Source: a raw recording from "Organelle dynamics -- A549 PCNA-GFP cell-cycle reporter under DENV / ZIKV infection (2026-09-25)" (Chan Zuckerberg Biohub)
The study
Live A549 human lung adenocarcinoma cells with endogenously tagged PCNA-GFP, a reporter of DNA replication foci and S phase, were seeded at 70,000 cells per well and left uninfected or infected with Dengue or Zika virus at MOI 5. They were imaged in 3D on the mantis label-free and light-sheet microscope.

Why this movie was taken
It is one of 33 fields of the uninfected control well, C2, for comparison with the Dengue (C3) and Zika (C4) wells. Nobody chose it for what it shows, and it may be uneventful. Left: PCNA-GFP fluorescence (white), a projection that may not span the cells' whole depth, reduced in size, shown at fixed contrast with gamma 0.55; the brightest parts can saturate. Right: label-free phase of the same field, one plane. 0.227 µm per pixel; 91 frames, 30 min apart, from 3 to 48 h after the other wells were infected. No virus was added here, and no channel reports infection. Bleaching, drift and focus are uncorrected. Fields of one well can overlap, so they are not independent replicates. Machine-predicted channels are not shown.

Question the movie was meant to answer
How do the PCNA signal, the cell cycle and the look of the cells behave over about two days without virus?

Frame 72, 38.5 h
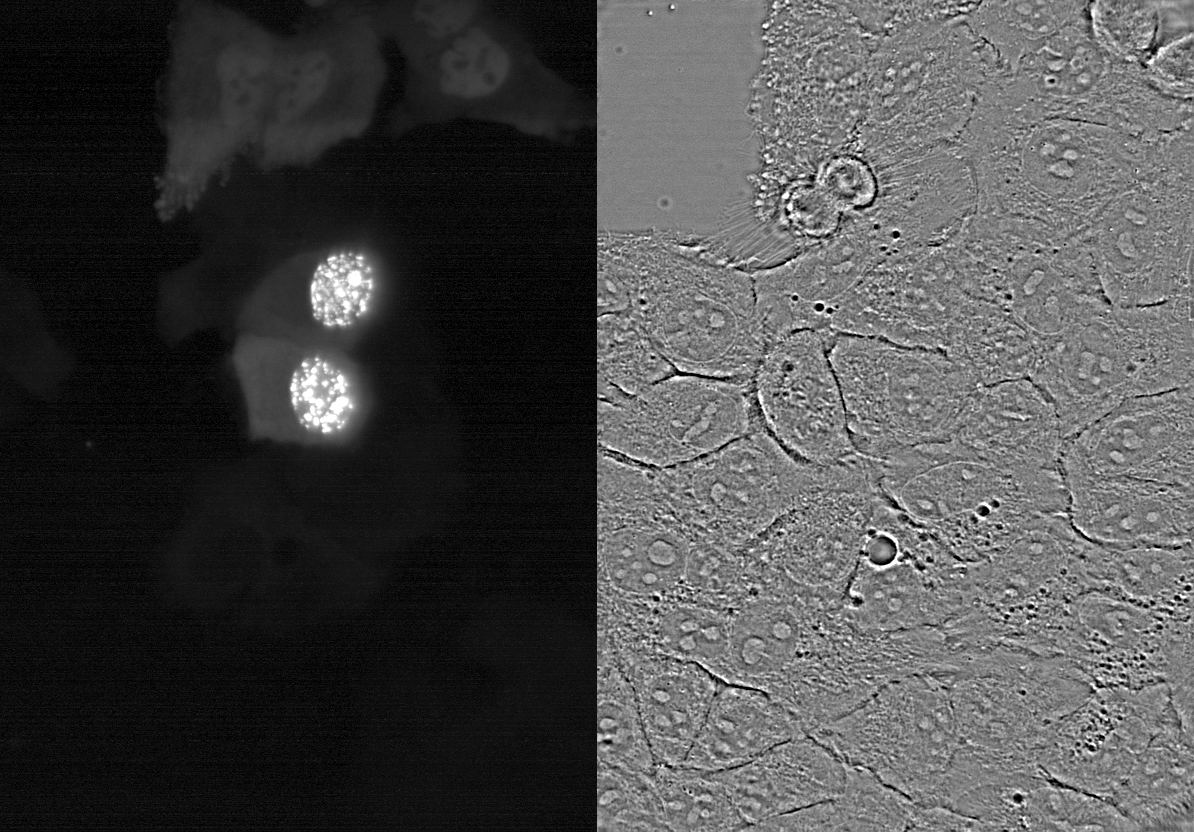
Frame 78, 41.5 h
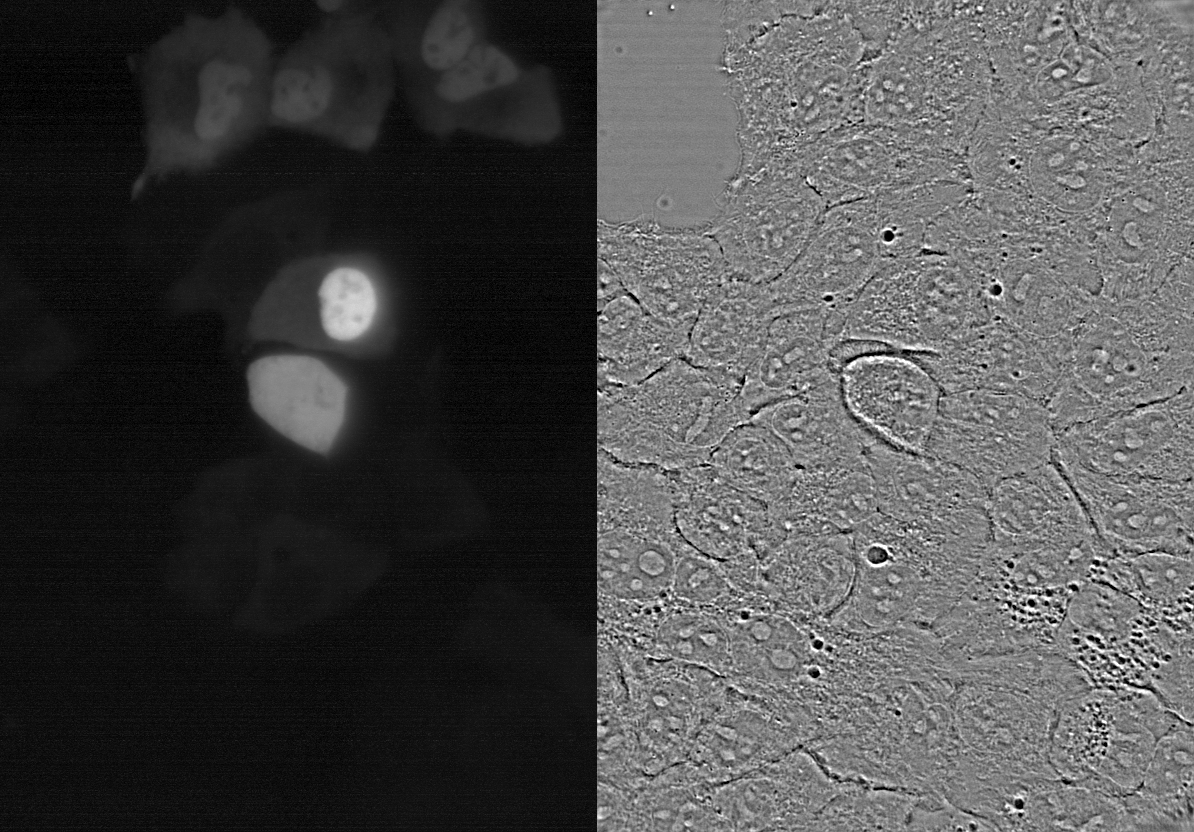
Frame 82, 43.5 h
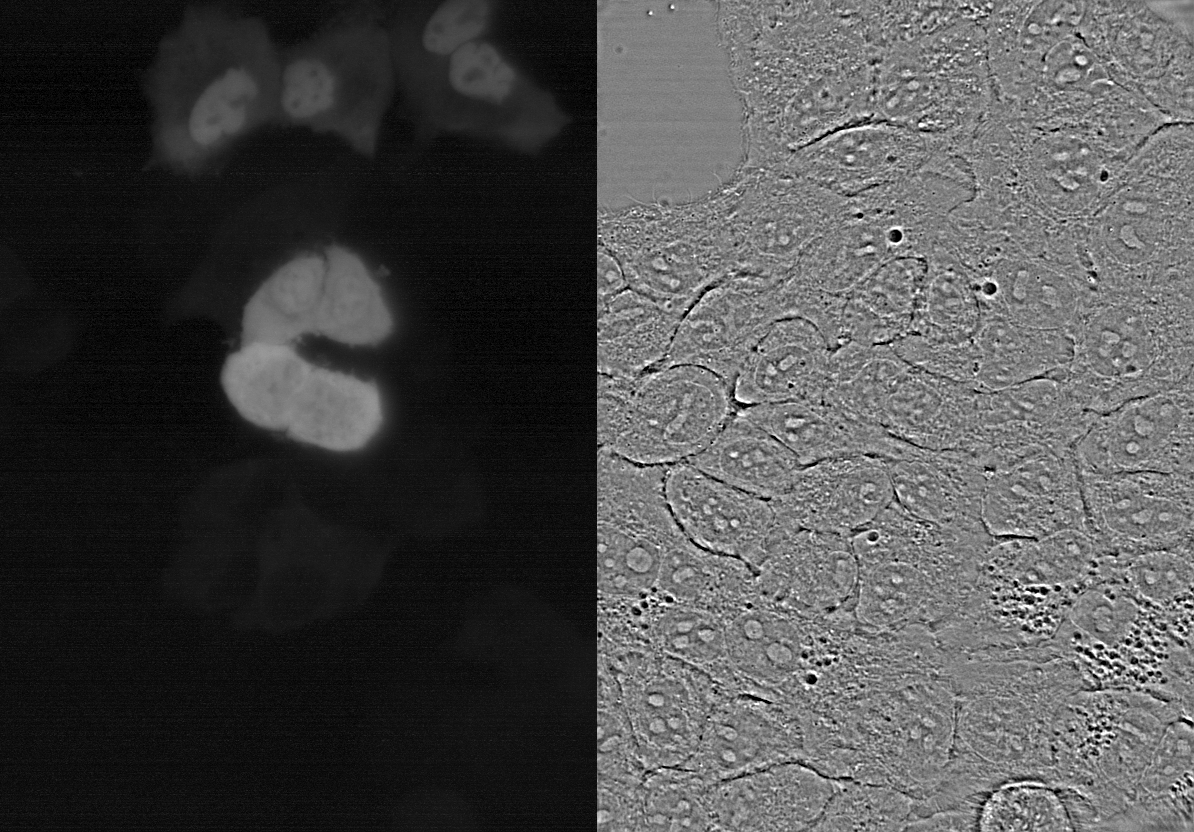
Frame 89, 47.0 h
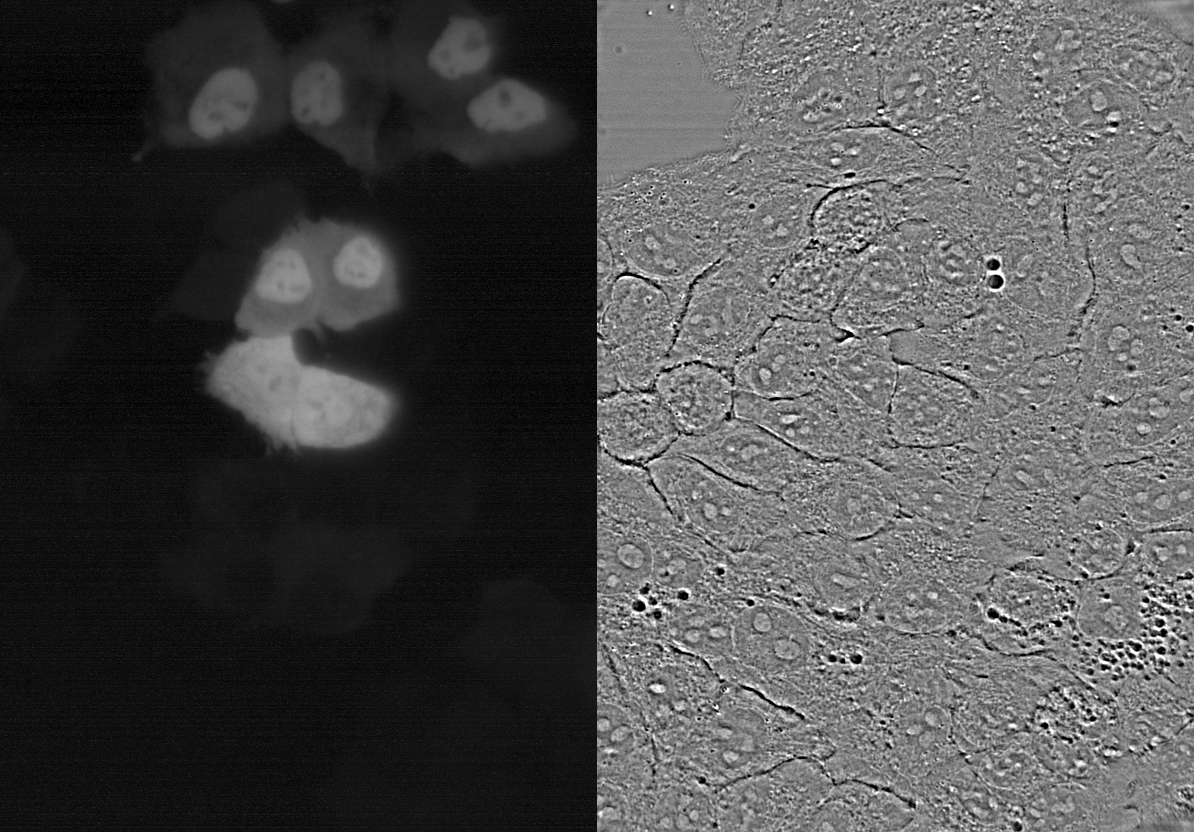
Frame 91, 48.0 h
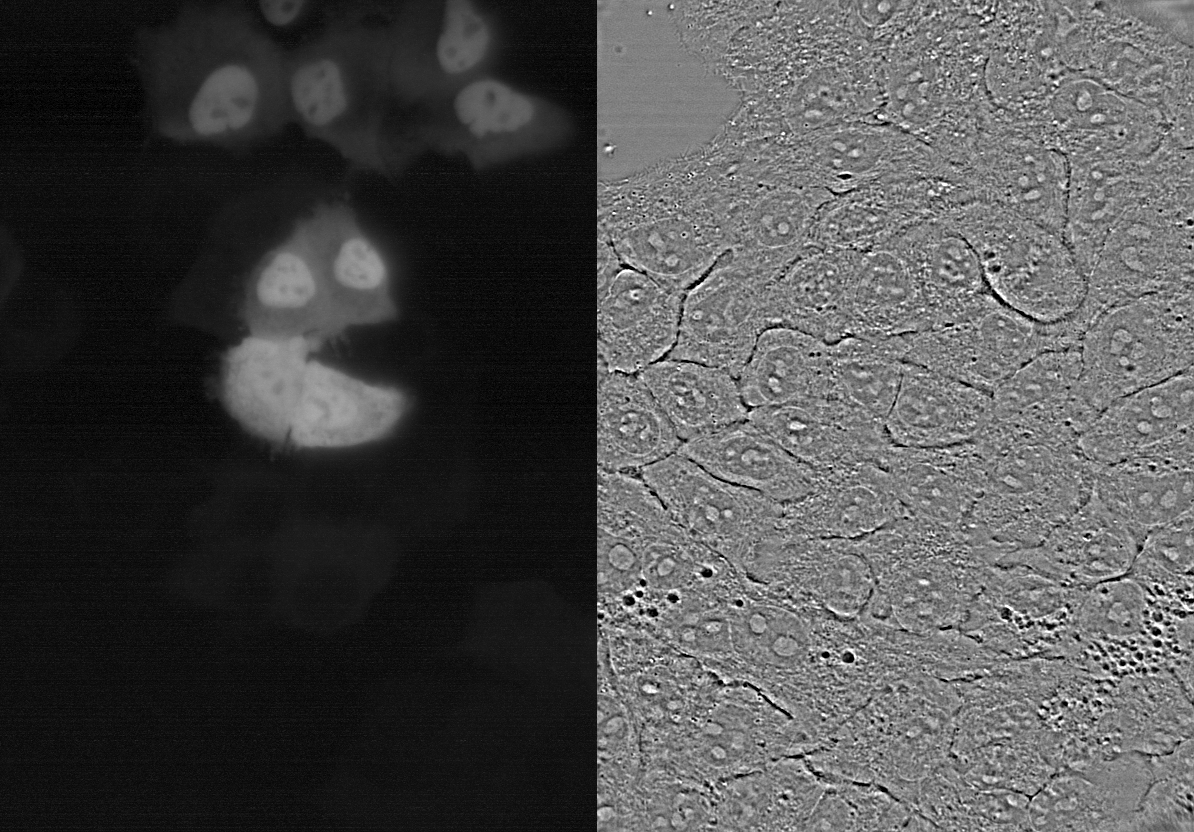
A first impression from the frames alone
One newborn pair fails to show nuclear PCNA recovery for about 6 h while its cousins recover within about 2-3 h. Seen: at 42.5 h the lower daughters show round central zones dimmer than their cytoplasm, and at 48 h their nuclei still barely exceed it. The upper pair was born slightly later but has distinct nuclear PCNA by 45 h and clear nuclei by 46.5-48 h. The earlier divisions at 12.5 and 16.5 h showed nuclei standing out within 30 min. Inference: slow or defective nuclear import, a leaky nuclear envelope, failure to exit mitosis fully, or thick overlying cytoplasm. The notes favour thickness. However, phase shows no strongly rounded cells there late on, so thickness alone deserves a test.

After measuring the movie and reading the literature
One newborn cell pair refills its nuclei late
In one field of uninfected lung cancer cells, both newborn cells of one division looked short of the replication protein PCNA in their re-formed nuclei for about three hours and then refilled slowly, later than their cousins, though the flattened image cannot fully exclude an effect of cell shape.

The decisive test, a single optical plane through each nucleus, could not be run: only projections are available. So the pattern is shown, its cause is not.

When a cell enters mitosis its nuclear PCNA spreads through the cytoplasm, and the daughters must take it back. In this uninfected field two sister cells divided 30 min apart at about 42 h, so four cousins can be compared.

In both lower daughters (2 of 2) the nuclei were darker than the cytoplasm for 3 h after anaphase (0.80-0.96), crossed 1 at frame 86, and reached 1.15-1.33 at frame 91. With the same hand-placed outlines the upper daughters were at 1.20-1.37 after 3 h and 2.1-2.5 at the end; automatic outlines gave 1.7 and 2.4-2.75. The lower pair was the slowest of 12 measured pairs; the 18 measurable daughters of the other 11 gave about 1.7 or more at 2-3.75 h by the automatic method, which favours bright nuclei. None of the 7 pairs measured in three other control movies repeated it. The reader's 'fails' is too strong: the nuclei do fill, the right one clearly.

Could the projection produce this? Partly, perhaps wholly. Image totals fall when cells round, which fits a maximum projection or a thin slab. A maximum projection would not readily make a nucleus darker than its surroundings; a slab missing the midplane, or taller surrounding cytoplasm, could. Against geometry, nuclear brightness itself was flat for about two hours, and phase shows respread cells with nucleoli by frame 83. Footprints do not decide: two measurements conflict.

A leaky envelope is less likely, because early exclusion is followed by steady filling. After frame 83 the right nucleus brightens about as fast as the cousins, the left more slowly.

The mother already differed. Her cytoplasm matched her sister's to about 27.5 h, then became about twice as bright, with a nuclear ratio of 4.6 against 9.9 before mitosis; thickening could also do this. Recovery is slower later in the movies (Spearman -0.87, ten hand-compiled, non-independent pairs; about -0.82 by hand once an omitted, contrary pair at 40 h is added). Time, crowding and brightness change together, so none can be named as cause.

My best reading, about 50%, is a genuinely slow return of PCNA to these two nuclei, with geometry the main rival at about 33%. The nearest paper opened (PMC5464964) reports low nuclear PCNA after mitosis; what is left as new is one lagging pair beside faster cousins. Force on the nucleus can raise transport, but that link is untested here. Two edge-clipped cells elsewhere might be similar and were not measured.

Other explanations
1. Geometry/projection as main cause (about 33%): tall compact cells, taller cytoplasm around the nucleus, light-sheet blur, or a thin slab missing the midplane. For: crowded late cells, smaller threshold footprint, brighter mother cytoplasm, projection may not span the depth. Against: N/C below 1, flat nuclear grey, respread cells with nuclei visible in phase. Not excluded.
2. Leaky or late-sealed envelope (about 10%). For: N/C near 1 at 2.5-4 h. Against: early ratio 0.8, then steady rise. Compact chromatin could mimic early exclusion.
3. Stronger cytoplasmic retention or export of PCNA (about 6%). For: mother's cytoplasm already high. Against: her N/C was 6-8 during S phase (foci may saturate, so approximate), and her cytoplasm equalled her sister's until 27.5 h.
4. Failed mitotic exit (about 1%): cytokinesis, respreading and nucleoli are seen.
5. Display saturation, bleaching or repeated frames: not supported; cousins in the same frames behave differently.

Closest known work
Nearest: PMC5464964 (opened, passages read): endogenous mRuby-PCNA in RPE-1 and other cells; PCNA spreads to the cytoplasm at envelope breakdown, and nuclear level stays low for 8-10 h after mitosis. Same reporter logic. Left as new: one pair's N/C below 1 for 3 h beside faster cousins; the passages read do not address this.
PMC3447815 (opened, passages read): PCNA chromobody in HeLa; GFP leaves the nucleus at breakdown; no refill kinetics in the passages read.
PMC7614780 (opened, passages read): nuclear force and stiff substrate raise N/C of facilitated cargo. Possible mechanism only; not mitotic exit, not PCNA.
PMC5023730 (opened, passages read): review of envelope and pore reassembly; not PCNA or lineage variation.
PMC5069676 (not opened, abstract only): PCNA export and cytosolic PCNA in drug-resistant HL-60.

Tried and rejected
Full-height-sum thickness as sole cause: not favoured (N/C below 1, totals fall on rounding), but thin-slab geometry remains open. Footprint: results conflict. Automatic outlines: contrast too low for the lower pair; failed early for main 36 h and several first frames (dashes). Watershed areas failed for the upper pair after f86, and automatic metaphase grey failed for main 12.5 h, so the a check blob mean was used. First tracking script returned nothing. Similar absolute uptake in all four cousins: withdrawn, the left lower daughter is slower. Time trend: other3 40 h and other2 43 h had been left out of a check.

